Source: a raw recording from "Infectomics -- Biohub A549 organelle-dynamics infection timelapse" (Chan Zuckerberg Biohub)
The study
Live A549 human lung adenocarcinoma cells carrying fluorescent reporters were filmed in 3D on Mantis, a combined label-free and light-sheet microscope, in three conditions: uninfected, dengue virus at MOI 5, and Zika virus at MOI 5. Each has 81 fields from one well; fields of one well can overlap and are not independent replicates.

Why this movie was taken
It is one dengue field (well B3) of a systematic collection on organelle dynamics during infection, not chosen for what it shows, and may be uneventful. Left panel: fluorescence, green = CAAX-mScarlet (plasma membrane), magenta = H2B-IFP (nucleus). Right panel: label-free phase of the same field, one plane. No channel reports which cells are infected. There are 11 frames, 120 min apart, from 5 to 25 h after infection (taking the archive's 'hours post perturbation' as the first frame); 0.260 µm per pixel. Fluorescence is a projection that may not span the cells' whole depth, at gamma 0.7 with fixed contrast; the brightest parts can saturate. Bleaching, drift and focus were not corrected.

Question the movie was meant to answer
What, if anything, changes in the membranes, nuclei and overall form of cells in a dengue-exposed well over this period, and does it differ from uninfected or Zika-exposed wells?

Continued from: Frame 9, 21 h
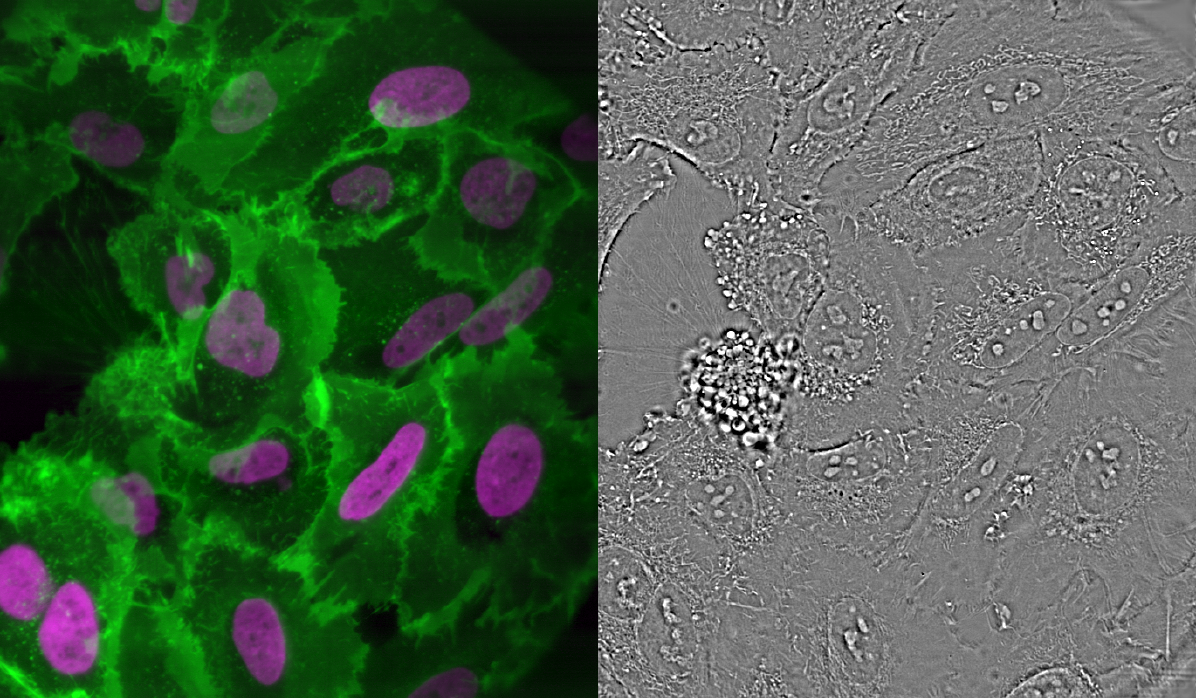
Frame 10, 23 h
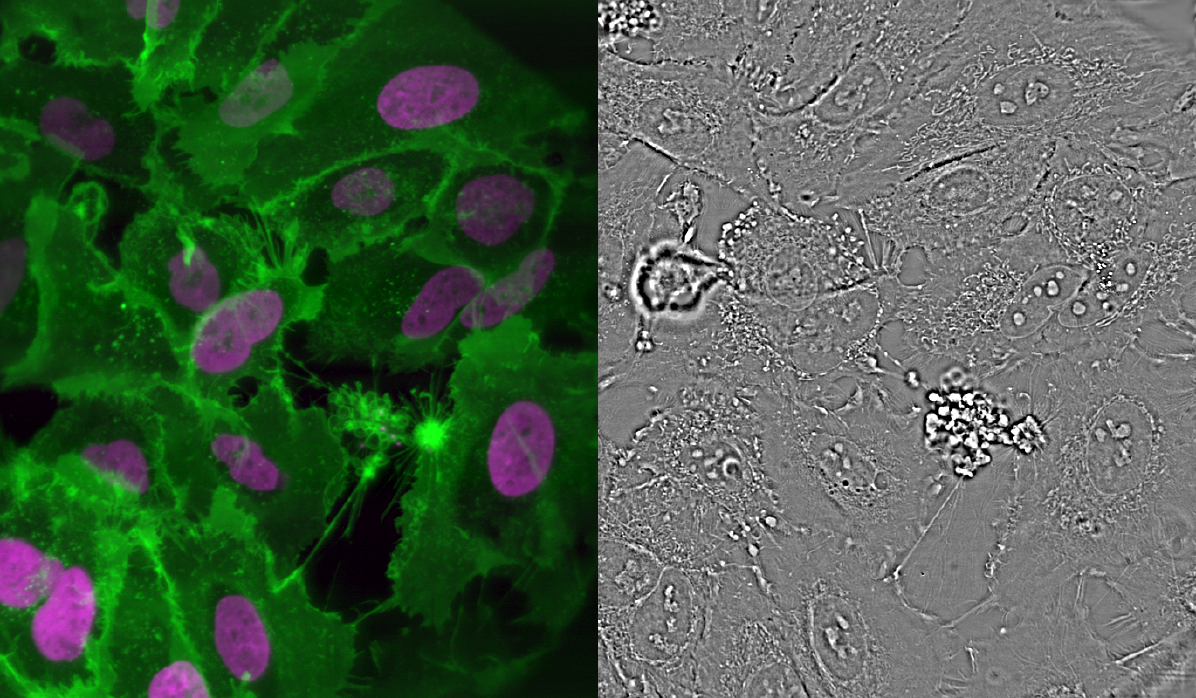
A second cell has collapsed, probably by apoptosis: the lower-central cell whose nucleus had narrowed into a slanted ellipse. Its bright, smooth nucleus at 21 h is gone. In its territory, CAAX now outlines a cluster of membrane spheres, a dense star-shaped remnant and long retraction fibres across bare substrate. Tiny H2B specks among the spheres, each only a few square micrometres, probably mark fragmented chromatin, making apoptosis likelier than mitosis here. Caspase-driven actomyosin contraction probably produced the blebs. Two losses in successive intervals are compatible with dengue-induced death, but this field alone has no infection marker to show it.

Neighbours are healing the earlier gap: a cell from the left has spread a smooth lamella across it. The binucleate cell's heap has left that spot and no H2B-bright daughters replace it, which fits death and detachment rather than mitosis. A haloed body above the lamella lacks matching H2B; it could be a detached remnant or a rounded cell above the projected depth. The granular cell beside the first heap has thickened, with refractile granules along its margin and a fan of CAAX strands on one side, probably retraction fibres.

The notched, two-lobed nucleus now looks like two overlapping smooth lobes, and the micronucleus persists beside its partner.

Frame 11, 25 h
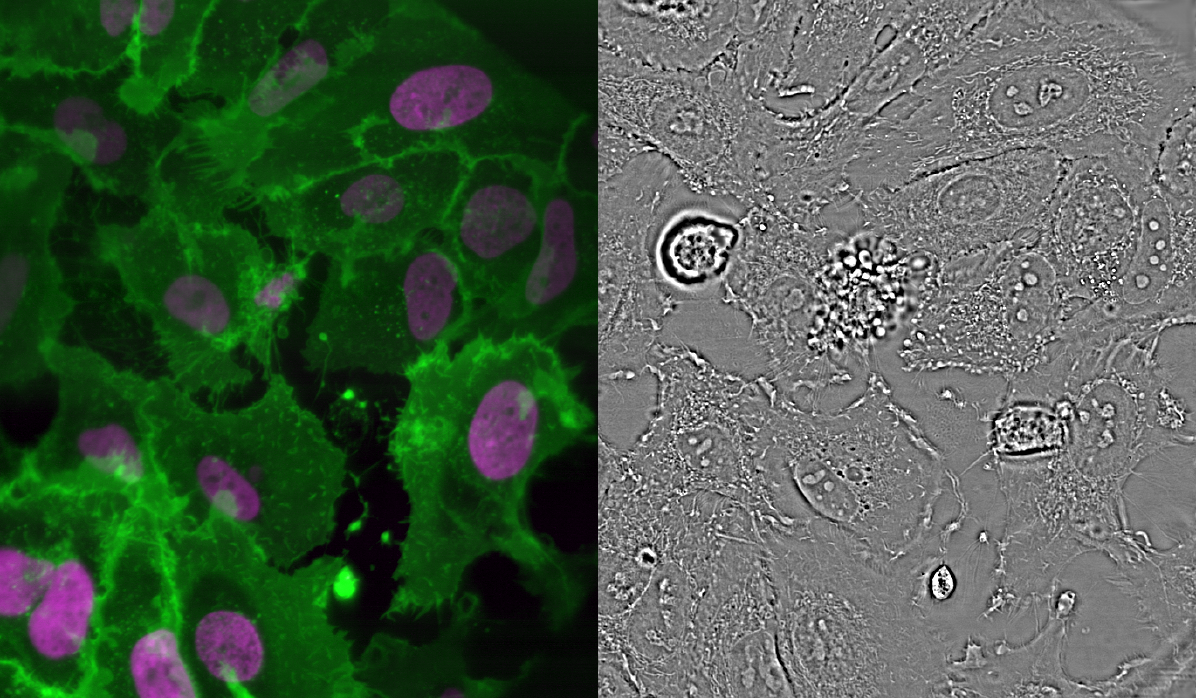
A third cell has collapsed, probably by apoptosis: the neighbour with the long-lobed, notched nucleus. Its large two-lobed H2B profile is gone, leaving a clumped, irregular body of about 73 µm² within a mesh of CAAX blebs, against roughly 335 µm² at 21 h, and phase shows a heap of refractile spheres there. The remaining H2B is no brighter than before, so most chromatin has fragmented, dispersed or risen above the projected depth rather than simply condensed. The heap and the lack of daughter nuclei make mitosis less likely but do not exclude it. The dimmer, thickened cell beside it has survived and spread again, with one smooth nucleus.

The cell that collapsed at 23 h has broken up, its blebs and star-shaped remnant replaced by scattered CAAX-bright fragments. A granular, H2B-free body against the right-hand neighbour may be part of the corpse. The lower-central survivor has spread a broad lamella toward this space, its nucleus now a smooth ellipse with the micronucleus beside it. Elsewhere margins have withdrawn, opening gaps, and the central daughters have moved apart.

Three losses in three intervals, after none in the first 14 h, suggest rising death. Three uninfected fields imaged the same way show no comparable blebbing heaps by 25 h, which argues against light exposure alone, but with no infection marker dengue remains only a likely contributor.

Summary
A549 cells hold a sheet together by balancing adhesion, lamellar spreading and actomyosin contraction. From 5 to 15 h the cells mostly closed the sheet: CAAX-labelled margins spread over bare substrate and then over one another, while some cells pulled away and left probable retraction fibres. Two probable divisions appeared by 9 h as paired smaller nuclei with matched H2B, so cells in this dengue-exposed well could still complete mitosis, but no clear division followed. A lower-right cell that thickened at 15 h had flattened by 17 h without condensing its chromatin. Several nuclei bent, notched and recovered as neighbours pressed on them, keeping their nucleoli.

From 21 h survival changed. The binucleate cell collapsed into a blebbing heap by 21 h, a lower-central cell by 23 h and the lobed-nucleus cell by 25 h, all probably by apoptosis. Chromatin evidence is best for the second, which left H2B specks. Neighbours spread into the first gap, but by 25 h retracting margins and corpse fragments had left the sheet more open.

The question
Membranes, nuclei and cell form vary locally and mostly reversibly through 19 h; the change is late collapse and a halt in growth of the sheet. Over 11 to 25 h the field area covered by H2B fell from 19 to 16%, while in three uninfected fields it rose (10 to 19, 13 to 24 and 18 to 23%), with rounding and new nuclei consistent with continuing division. No comparable blebbing heap was found in those fields, whereas another dengue field and the Zika field examined both had them, and H2B coverage did not rise in either. Imaging stress alone therefore explains the deaths poorly. This is a difference between a few fields from one well per condition, not proof of cause, because infection is unmarked; dengue and Zika wells were not distinguishable from these examples.

Other work both supports and tempers a viral reading: A549 cells given dengue at MOI 5 had lower levels of cell-cycle proteins at 28 h, yet that study saw no obvious morphological difference from mock and inferred little death then [PMC3966871]. Virus strain and imaging may matter. H2B dimming is not a dengue effect, since uninfected nuclei dimmed similarly.

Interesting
Two of the three lost cells had abnormal nuclei, one binucleate and one lobed. Failed division may have left them less tolerant of stress. Confidence is low, since another closely paired, very H2B-bright nuclear profile persisted to 25 h. Score nuclear shape at 5 h against later death across all fields and conditions, treating overlapping fields as dependent.

The lobed-nucleus cell lay directly beside the first heap and collapsed about 4 h later, while the dimmer cell touching both thickened and then respread. Dying cells might sensitise neighbours through lost adhesion or released signals, or neighbours might share infection. The proximity is clear, but the cause is unknown. Test spatial clustering of deaths with a caspase reporter, and envelope or NS3 staining.

Refractile granules increased around the binucleate nuclei from 17 to 19 h, before that cell collapsed, but other granular cells survived and uninfected fields also became more granular late on. Staining for lipid droplets, lysosomes and ER would show whether any of this is viral remodelling.

A scalloped nucleus at 19 h became bean-shaped by 21 h and elliptical by 25 h, with a probable micronucleus beside it. I am fairly confident the shape change was reversible deformation, less so about the micronucleus. Lamin and cGAS staining with 3D reconstruction would test envelope rupture and innate sensing.

